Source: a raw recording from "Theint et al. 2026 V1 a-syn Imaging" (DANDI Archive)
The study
Lewy body dementias involve alpha-synuclein aggregates in cortical neurons and impaired visual perception. The authors inject primary visual cortex (V1) of Thy1-jRGECO1a mice with alpha-synuclein pre-formed fibrils, which seed aggregates, or a control solution, and image the awake mice through a cranial window over the following months.

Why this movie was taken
It samples activity during visual stimulation 8 months after injection; the file does not say which injection this mouse got. Two-photon imaging of upper-layer V1 (depth not given), awake and head-fixed. jRGECO1a is a calcium indicator that brightens in neurons and their processes when they fire; it does not report aggregates. Left: fluorescence, fixed contrast. Right: same field, dF/F above each pixel's 30th percentile, black 0% to white +60%; faint flickering grain is photon noise. Gratings in one of 8 directions were shown to the opposite eye for 1 s, with 3 s gray between; onset times and directions are unknown. Excerpt of 59.6 s, 150 frames, each averaging 4 raw frames (0.4 s). Pixels 1.1 µm. Frames rigidly aligned; motion in depth and bleaching uncorrected.

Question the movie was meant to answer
Which cells or processes in this field change brightness during the grating session, when, where, and how strongly?

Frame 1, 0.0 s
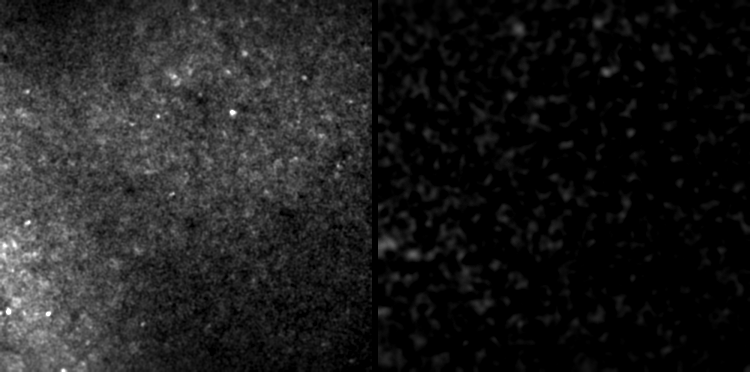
Upper-layer V1 in this awake mouse is close to its resting level, with no cell or process clearly firing. The indicator fills a dense felt of dendrites and axons, the neuropil, seen as a grainy haze that is brightest along one edge of the field. Clear cell bodies with dark nuclei are hard to pick out, so much of the signal probably comes from fine processes, some belonging to pyramidal cells whose bodies lie deeper. The few compact bright points barely register in dF/F, so they are steady at this moment. They could be processes cut in cross-section, or age-related autofluorescence, or indicator held in lysosomes, which other work reports in these Thy1 lines (PMC6181368).

When a V1 neuron spikes, voltage-gated channels admit calcium, jRGECO1a binds it and brightens within a fraction of a second, then fades quickly as calcium is cleared. In V1 of Thy1-jRGECO1a mice the signal halves within about 0.11-0.18 s after a visual response (PMC6181368), so a short burst can be mostly gone in one 0.4 s frame. Many mouse V1 neurons prefer particular grating directions, so each 1 s stimulus should recruit a different subset, while running and arousal can raise activity across the tissue. The recording asks how well that response survives 8 months after injection, though aggregates themselves are invisible here and the treatment is unknown. For now, dF/F shows only faint grain and a few weak patches, which one frame cannot separate from noise.

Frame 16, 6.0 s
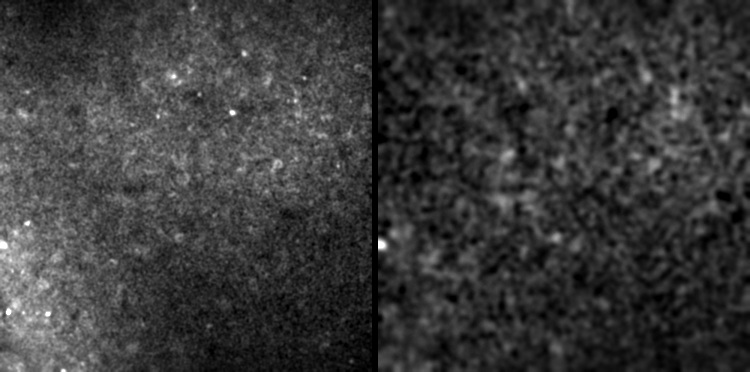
The neuropil is now active in brief, field-wide waves rather than resting. Fluorescence rises by about 9% near 1.6 s, by about as much at 3.6-4.0 s, and by 11% now, and it is back near rest at 2.4 and 4.8 s. Calcium rising in many dendrites and axons together would do this, as local and incoming fibres fire and then clear their calcium. The rises near 2 and 6 s fit a 4 s grating cycle, but the one near 4 s does not, so arousal or spontaneous activity may contribute. The fine pattern of bright points and cells stays the same through all three waves, so a change of imaging depth is not needed to explain them.

Individual cells also respond. A ring-shaped soma below and left of centre flares at 1.2 s, before the first wave peaks, and again at 3.6 s, probably two short bursts of spikes. One compact spot toward the right flares at 4 s, is fading at 4.8 s and is gone now, as a brief transient in a process or small cell should. Another, at the edge beside the brightest neuropil, is raised at 4 s and now but not at 4.8 s. A small ring with a dark centre right of centre, probably a soma with indicator excluded from its nucleus, has begun to brighten.

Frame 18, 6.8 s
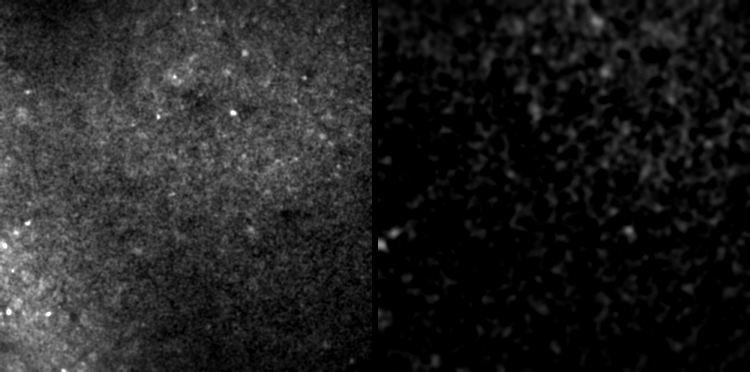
The field-wide neuropil activity ends within 0.4 s, at about the speed expected once the fibres stop firing together. dF/F remains raised at 6.4 s, falls by about three quarters at 6.8 s, and leaves a weak residue mainly in the upper right of the field. With a half-decay of 0.11-0.18 s, reported for jRGECO1a in V1 of these mice (PMC6181368), calcium clearance alone can remove that much in one frame.

The ring-shaped probable soma behaves as a firing cell would: its dF/F reaches about 40% at 6.4 s and is almost gone by 6.8 s. Its outline fades with it, since a resting cell barely stands out from the neuropil here. The compact steady points stay in place, and the pattern of fine structure is no different after the fall than before it, so a shift in imaging depth is not supported at this step.

The compact edge spot stays strong through 6.4 s and then weakens to about half. A neighbour is raised at 6.4 and 6.8 s, and its signal holds while the tissue around it falls, so it may be firing a little later.

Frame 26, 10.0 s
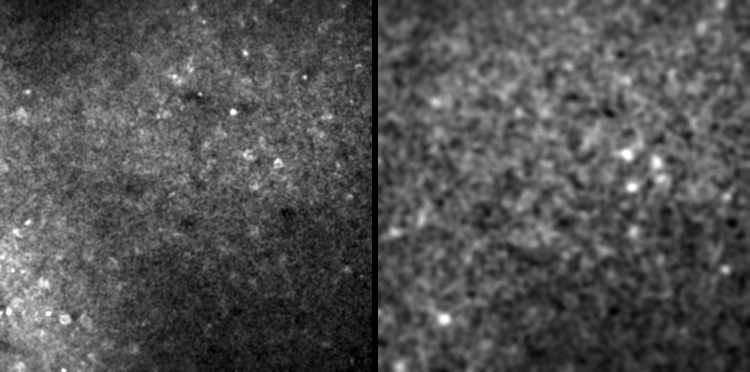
A small group of neurons probably fires together by 10.0 s, as the neuropil around them also brightens. Four or so compact spots right of centre reach near the top of the dF/F scale, as does another beside the brightest neuropil. Several are rings in raw fluorescence, as expected of cell bodies with indicator excluded from the nucleus, so these are better soma candidates than the steady points.

Before this the tissue was quiet: dF/F is almost absent at 7.2 s, two neighbouring spots near the centre flare at 8.0 s and are gone at 8.4 s, and another lights briefly near the top edge. The neuropil rises modestly by 8.8 s, then jumps between 9.6 and 10.0 s. Peaks near 2, 6 and 10 s suit a 4 s grating cycle, strengthening but not proving a visual drive. Depth shift still contributes: one previously steady point vanishes at 10.0 s, although the brightest stays, so some rings may have moved into focus.

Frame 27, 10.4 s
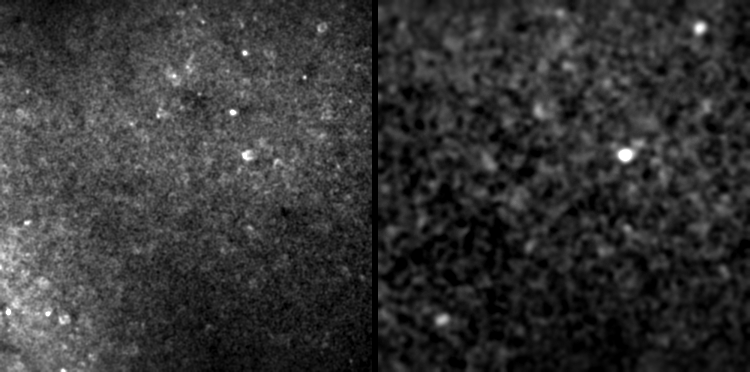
One neuron right of centre now stands out as the field-wide signal falls, so it is probably firing on its own account. Its soma, a faint ring at 10.0 s, becomes much brighter in raw fluorescence and climbs from about +70% to about +100% dF/F, while the surrounding neuropil loses roughly half of its rise. Spikes loading this cell with calcium would explain a rise against that trend.

Its companions do the opposite. The nearby ring to its right drops from about +56% to +17%, and the probable soma beside the brightest neuropil dims but remains. Losses of this size within 0.4 s fit calcium clearance by jRGECO1a, so these cells probably just stopped firing sooner. A small ring that emerges near the upper right corner could be firing or newly in focus.

A depth shift is also real here: one of the bright points near the top gains about a quarter in brightness from 9.6 to 10.4 s and stays bright. The new focal plane may add to the brightest cell's rise and reveal the corner ring, but the neuropil is falling while the plane holds, so the wave itself was mostly calcium.

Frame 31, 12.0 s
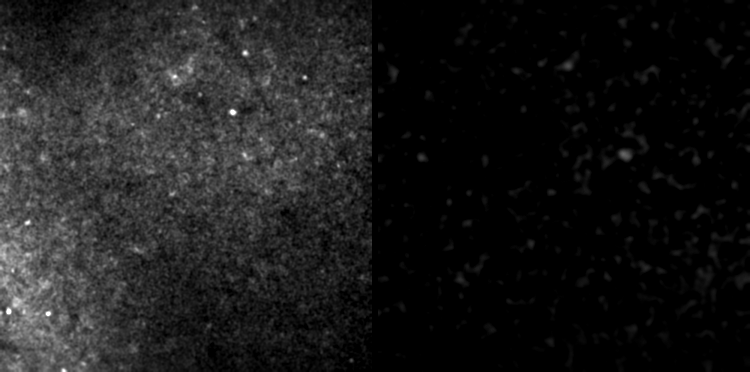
The tissue returns to a quiet state, and the neuron right of centre clears its calcium. Its dF/F drops from the top of the scale to about a quarter by 10.8 s and is lost in the grain by 11.6 s. The probable soma beside the brightest neuropil disappears at the same step. Losing about three quarters in 0.4 s fits the fast decay of jRGECO1a in these mice, and the bright points near the top hold between 10.4 and 10.8 s, so the cell need not have left the focal plane. Its faint return at 12.0 s could be a few spikes.

The neuropil also completes its fall by 10.8 s and stays within about 1% of baseline to 12.0 s. Against this quiet background, a small probable soma or process in the upper right is raised at 10.8 and 11.2 s, then fades, as a brief calcium transient would, and a left-edge spot peaks at 11.2 s. The lull fits the gray period of a 4 s cycle, without proving it.

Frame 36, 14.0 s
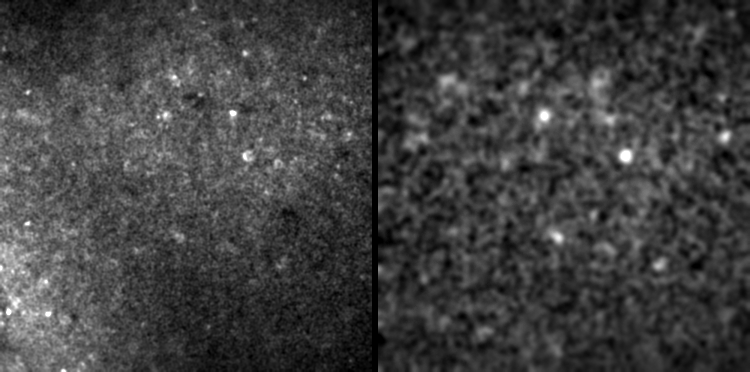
Individual neurons fire at different moments, first with a small field-wide rise at 12.4 s and then before a larger one at 14.0 s. A probable soma in the brightest neuropil lights up at 12.4 s, holds at 12.8 s as the surrounding neuropil dims, and is nearly gone by 13.2 s. A spot near the top edge toward the right flares only at 12.8 s. Bright points beside them hold steady, so short bursts of spikes explain these better than a depth shift, and their fast loss is what clearance by this indicator predicts. A left-edge cell or process then flares at 13.2 s in otherwise quiet tissue.

The neuron right of centre brightens at 12.4 s, fades by 13.2 s, and returns at 14.0 s as a bright ring at the top of the dF/F scale. A cell left of centre begins rising at 13.6 s, before the neuropil jumps by about 13%, so it is probably firing too. The 14.0 s rise extends the 2, 6 and 10 s series, making visual drive more plausible, while the smaller one at 12.4 s is off that cycle. Nothing in the steady points suggests a new depth step with either rise.

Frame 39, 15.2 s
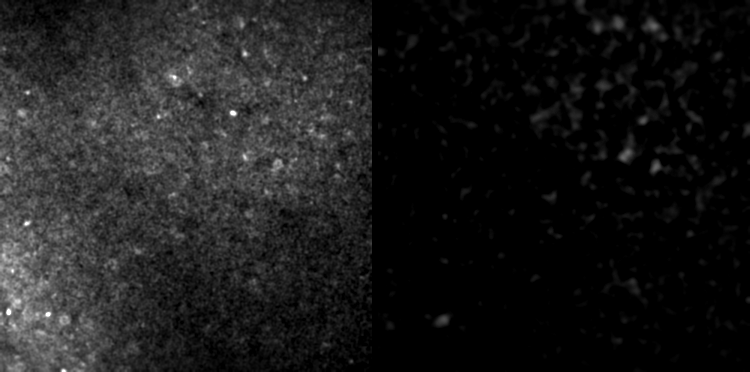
A neuron in the brightest neuropil, at the lower left, probably fires as the 14.0 s field-wide rise is already subsiding. Its soma appears as a clear ring at 14.4 s and brightens further at 14.8 s, to the top of the dF/F scale, while the surrounding neuropil dims, so spikes are a better explanation than the shared rise. By 15.2 s its dF/F is weak, though a faint ring remains, as expected while calcium is cleared.

The cells left and right of centre peak earlier and decline over 14.4 and 14.8 s. A third, just below centre, peaks at 14.4 s, one frame after the neuropil. These staggered times argue against one common cause, but the visual stimulus is still untested.

The neuropil falls in stages, from 13% to 10, 6.5 and then under 1% dF/F at 15.2 s. This is slower than clearance alone, so some fibres probably keep firing until about 14.8 s before the last of the signal is cleared. The brightest steady points persist and the fine structure does not change at 15.2 s, so a depth shift is not needed for this ending.

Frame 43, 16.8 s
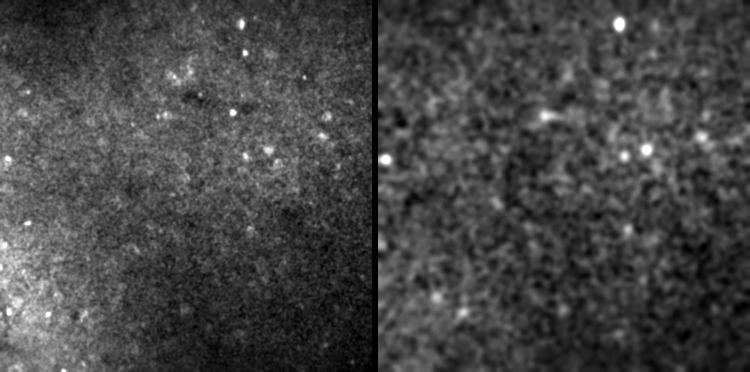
Several probable neurons or cross-cut processes fire in quick succession, first standing out against nearly quiet tissue and then joined by a field-wide neuropil rise of about 16%. The last residue is nearly gone by 15.6 s and the neuropil lifts only weakly at 16.0 s. At 16.4 s four compact spots, one near the top edge and three around the upper centre, reach or approach the top of the dF/F scale. By 16.8 s the top one is still strong, one beside the dark patch has dropped out, and new spots light up at the left edge, toward the right and right of centre.

The 16.4 s events come first, in an unchanged focal plane, so spiking explains them well. At 16.8 s, however, a steady point near the top brightens by about a third while other fine structure changes, so the brain probably moved in depth as the wave arrived. Some of the newly lit spots may therefore be cells entering focus.

This rise comes nearly 3 s after the 14.0 s one, so, like those near 4 and 12.4 s, it falls outside the 4 s series. With a movement in depth at the same moment, running or arousal is a likely cause.

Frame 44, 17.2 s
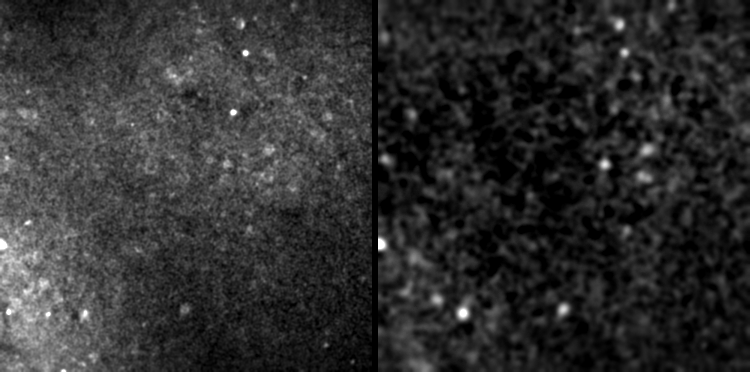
Several probable neurons in and near the brightest neuropil brighten as the field-wide rise of 16.8 s subsides, some by firing and some probably by entering focus. A probable soma at the lower left and a ring-shaped one below centre, both already raised at 16.8 s, strengthen to about +75% and +66% by 17.2 s, and a cell or process at the left edge also climbs. Spikes adding calcium to these cells would explain their climb while the surrounding tissue dims.

The focal plane has also moved, however. One of the bright, previously steady points near the top, which jumped at 16.8 s, stays bright, and much of the finer structure now differs from that of the first 16 s. Right of centre one compact spot vanishes while another appears nearby, which fits the same shift. The new somata therefore cannot be counted as firing with confidence.

The neuropil falls by a little more than half in this step, from 15 to 7% dF/F, at least as slowly as calcium clearance allows. The cell right of centre dims at a similar rate yet keeps its outline, so its decline fits calcium decay better than loss of focus.

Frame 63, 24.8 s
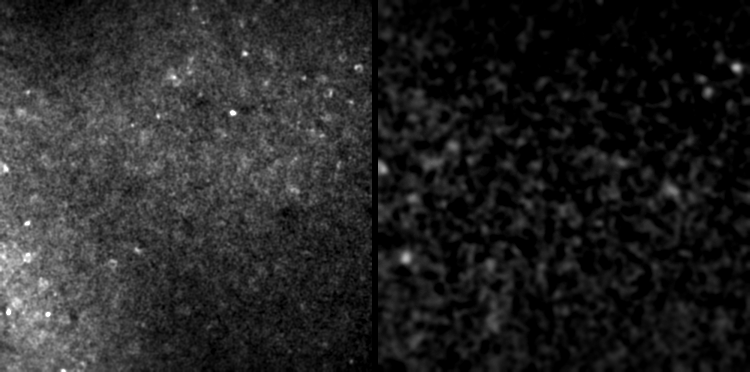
V1 goes through two deep lulls separated by one strong field-wide rise at 21.6-22.0 s. By 18.4 s the cells active at 17.2 s have mostly faded; the lower-left probable soma leaves a weak signal in the same place until 18 s. dF/F is close to empty at 19.6 s and again at 23.6 s, while the brightest steady points persist, so the tissue can rest without obviously leaving focus.

Between those lulls the lower neuropil stirs faintly at 20.8 s. The whole field then brightens by about 12% at 22.0 s, as strongly as at 6 s, with a cell near the centre, one near the top edge and a few others raised, before falling to a quarter of that by 22.4 s. A smaller rise of about 6% follows at 24.4 s. By 24.8 s different candidates are lit: one in the brightest neuropil, one at the left edge and a ring near the upper right corner, which also stood out at 24.4 s. This ring lies nearer the right edge than the one seen at 10.4 s, so it is a different cell.

The 22.0 s rise lands on the series at 2, 6, 10 and 14 s, while the 18 s position is almost silent. That favours visual drive with variable strength. The bright point near the top that jumped at 16.8 s slowly returns toward its earlier level by 23 s, so the brain probably settles back in depth.

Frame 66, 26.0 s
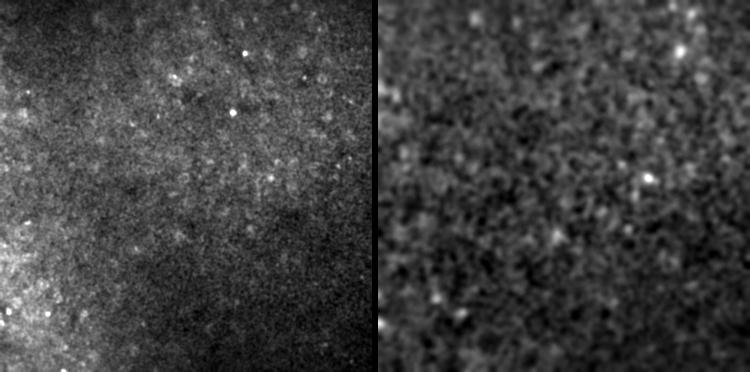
V1 returns to field-wide activity after a very brief lull, and a few neurons or processes probably fire more strongly than the tissue around them. The lower-left, left-edge and corner-ring candidates from 24.8 s are lost from dF/F by 25.2 s, when the field is almost empty; only a spot beside the corner ring lingers. The neuropil then brightens in two steps, at 25.6 and 26.0 s, to about 14% across all parts of the field.

Three neighbouring spots right of centre light up at 25.6 s. One climbs to the top of the dF/F scale by 26.0 s while its two companions weaken, so these probable cells or processes do not simply follow the shared rise. Another near the upper right strengthens over both steps.

A steady point near the top gains about a quarter in brightness by 26.0 s, so the brain probably moves in depth again as this wave begins. The dark patches and brightest points hold, so the shift is small. A peak near 26 s means that six of the seven cycle positions from 2 s on now carry a clear rise. Off-cycle rises show that other drives act too, but a visual response to the gratings has become the likelier explanation of the series.

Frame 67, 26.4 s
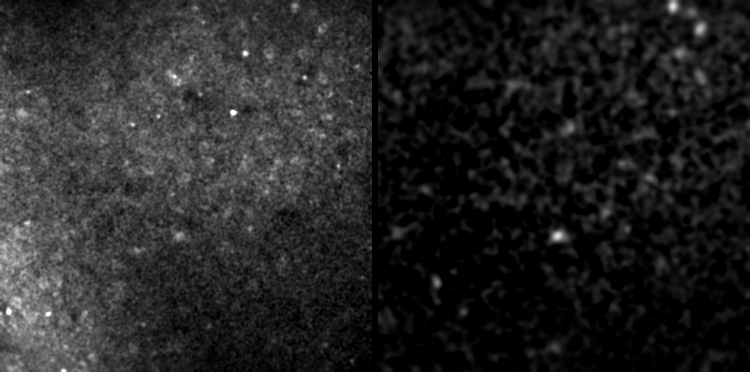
A neuron just below centre probably keeps firing as the field-wide activity collapses. Its soma, already moderately raised at 26.0 s, climbs to near the top of the dF/F scale at 26.4 s and stays in place in raw fluorescence, while the surrounding neuropil falls almost to baseline. Calcium added by spikes would explain this rise against the trend. It lies where the cell below centre peaked at 14.4 s, again one frame after the neuropil, so the same neuron has probably fired late in two waves.

The neuropil loses most of its signal in one 0.4 s step, leaving residue mainly in the upper right, as at 6.8 and 15.2 s. About a tenth of the rise remains, which is at the fast end of what calcium clearance by this indicator allows. The upper right may simply keep firing a little longer. The brightest points and the point that shifted with the onset of the wave hold their level through this fall, so a return in depth does not explain it. Two spots near the top edge brighten as the upper-right one weakens, again suggesting cells with different timing.

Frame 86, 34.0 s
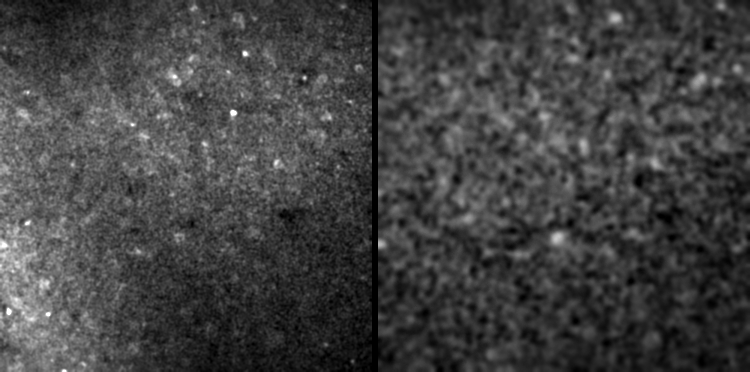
V1 stays moderately active from 28 to 31 s rather than quiet, with neurons firing in turn, then the neuropil rises field-wide by about 14% at 34.0 s. The cell just below centre has faded from dF/F by 27.6 s, when two left-edge spots light up. The bright points dim or smear together for one frame at 28.0 s, so the brain probably jolts then, and recover by 28.4 s. The neuropil afterwards holds at about 5-7%, with a peak near 10% at 30.0 s. The cell below centre is raised with that peak, as is one right of centre; another below and right of centre flares at 28.0 and 30.0-30.8 s. A ring-like probable soma in the lower-left corner is strong at 28.8 s and weakly raised at 30.4 s.

The corner ring of 24.8 s fires again between 32.4 and 33.2 s, joined at 32.8 s by a neighbouring spot. It is still well above +60% dF/F at 33.2 s, when the neuropil is at its emptiest, which is strong evidence for its own spikes.

By 34.0 s the neuropil is brightest across the upper and central field, and the cell below centre is raised again in its earlier place. The 30 and 34 s peaks continue the 4 s series, and no depth step accompanies the latter.

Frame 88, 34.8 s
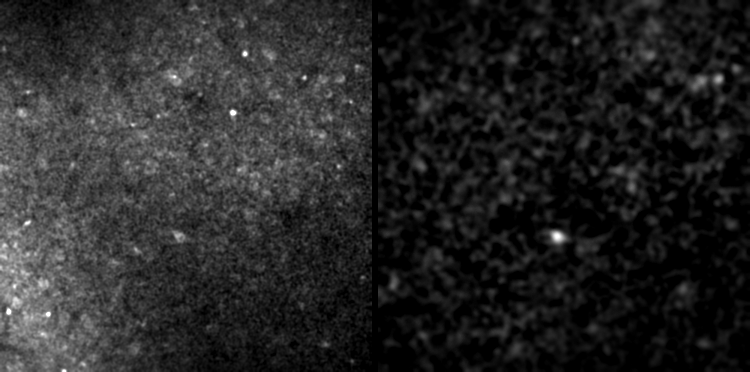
The neuron just below centre probably continues firing as the field-wide activity drains away, because its signal climbs at each step, from +46% to about +62% dF/F by 34.8 s. The neuropil falls over the same two steps, by half at 34.4 s and to under 4% at 34.8 s. Two spots left of centre stand out only at 34.4 s, whereas an upper-right pair persists.

This neuron also peaked after the neuropil at 14.4 and 26.4 s. The repeat suggests that it fires slightly later or longer than its neighbours. Its soma changes from a faint ring to a filled, angular body, which could mean a different slice through the cell, but the steady points and the rest of the fine structure do not change over these frames. A depth shift is therefore unlikely here, and sustained spiking is the better reading.

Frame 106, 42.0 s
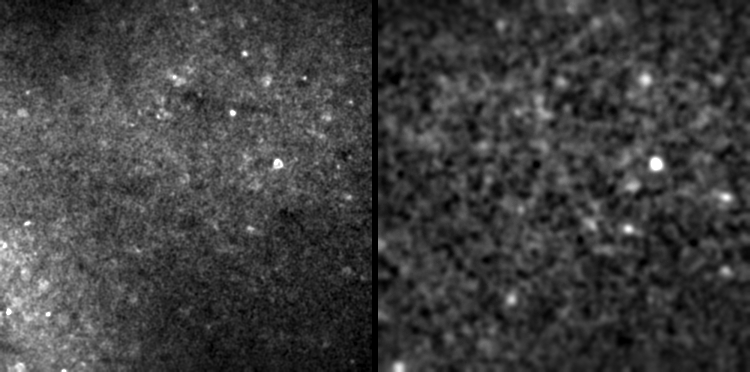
A neuron right of centre probably fires strongly at 42.0 s, as a field-wide rise of about 13% follows a smaller one at 40.0-40.4 s. Its soma is a bright ring around a dark nucleus, about as bright in raw fluorescence as the steady points and above +90% dF/F, whereas it barely stood out at 40.8 s. It lies where a ring fired at 6.0-6.4 s, and where the right-hand companion stood in the group at 10.0 s; the neuron that dominated at 10.4 and 14.0 s is a different cell beside it. Several weaker spots around it and near the right edge brighten too.

Before this, the cell just below centre is gone by 36.0 s, the neuropil lifts at 36.4 s, and it is low at 37.2 s apart from a lower-left spot. It lifts modestly again at 38.4 s. The ring-shaped soma below and left of centre that fired at 1.2 s is weakly raised at 39.6 s and peaks near +90% at 40.0 s, far above the 8% field-wide rise around it, which favours its own spikes. The corner ring fires at 40.4 s.

Rises near 34, 38 and 42 s suit the 4 s cycle, though that near 38 s is weak. The steady points hold their brightness at 42.0 s, and the shared rise is far too small to explain the bright soma.

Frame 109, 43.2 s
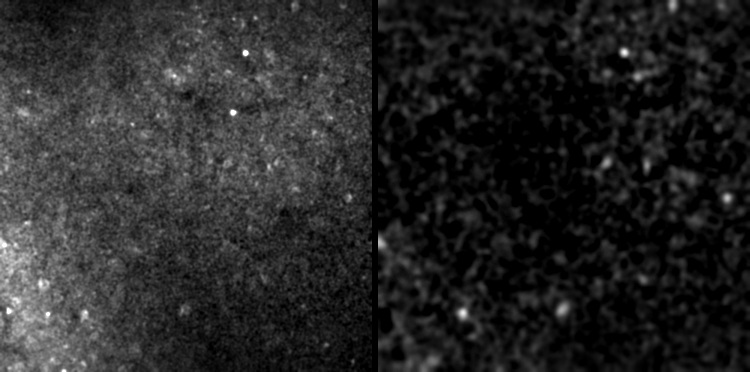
V1 returns toward rest as the field-wide activity subsides, and the brain moves in depth while it does. The neuropil rises to about 16% at 42.4 s, when the compact points appear smeared along one axis, as when a mouse moves within a frame. At 42.8 s one upper steady point gains an eighth in brightness and keeps it, so the focal plane has probably settled at a new depth. By 43.2 s the neuropil has fallen to 4% dF/F.

The neuron right of centre declines from +92% to +72% and then +22% by 42.8 s. That last drop fits calcium clearance, though loss of focus may add to it; its 42.0 s peak came before the shift. A cell or process near the right edge climbs steadily from 41.6 s to about +120% at 42.8 s and is halved at 43.2 s, a plausible calcium decay, although part of its last gain may come from focus. An elongated spot in the upper right flares at 42.8 s.

Two probable somata then emerge by 43.2 s, one in the brightest neuropil and one below and left of centre. They sit where the two somata appeared at 17.2 s, also just after a depth shift. Their joint return with the same focal plane suggests that focus, more than firing, reveals them.

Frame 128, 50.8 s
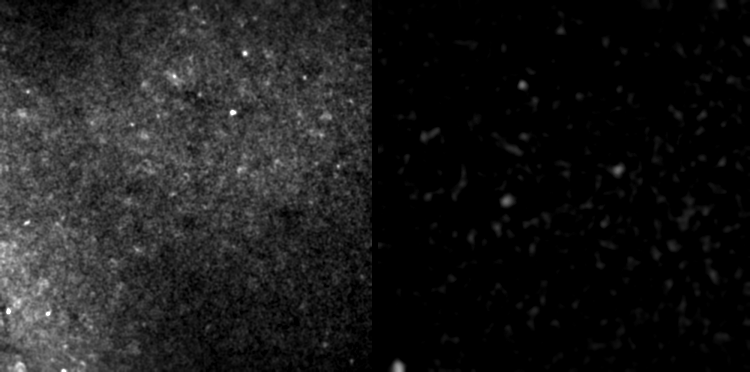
V1 alternates between quiet spells and field-wide neuropil rises near 45.6 and 50.0 s, while a few neurons probably fire on their own schedule. The two probable somata that emerged at 43.2 s are gone by 44.4 s. A cell or process near the top edge, weak at 43.2 s, is strong at 44.0-45.6 s, peaks near +100% dF/F at 44.4 s and is almost absent at 47.2 s. Its rise begins in quiet tissue, which favours local spiking. A companion toward the upper right corner flares at 44.4 s and returns weakly at 46.0 s. Cells in the lower-left corner peak at 45.2 s, and the corner ring and the cell just below centre are raised around 45.6-46.0 s.

The two neuropil rises are about equal, close to 10% each, with a long lull from 47.6 to 49.2 s between them. Each is mostly gone within 0.8 s. This spacing again suits the grating cycle. By 50.8 s the field is almost empty except for a lower-left corner soma, raised since 50.0 s, and a few weak spots and short streaks, perhaps dendrite segments. The bright steady points persist and no new depth step appears, so falling activity is the simplest account of this lull.

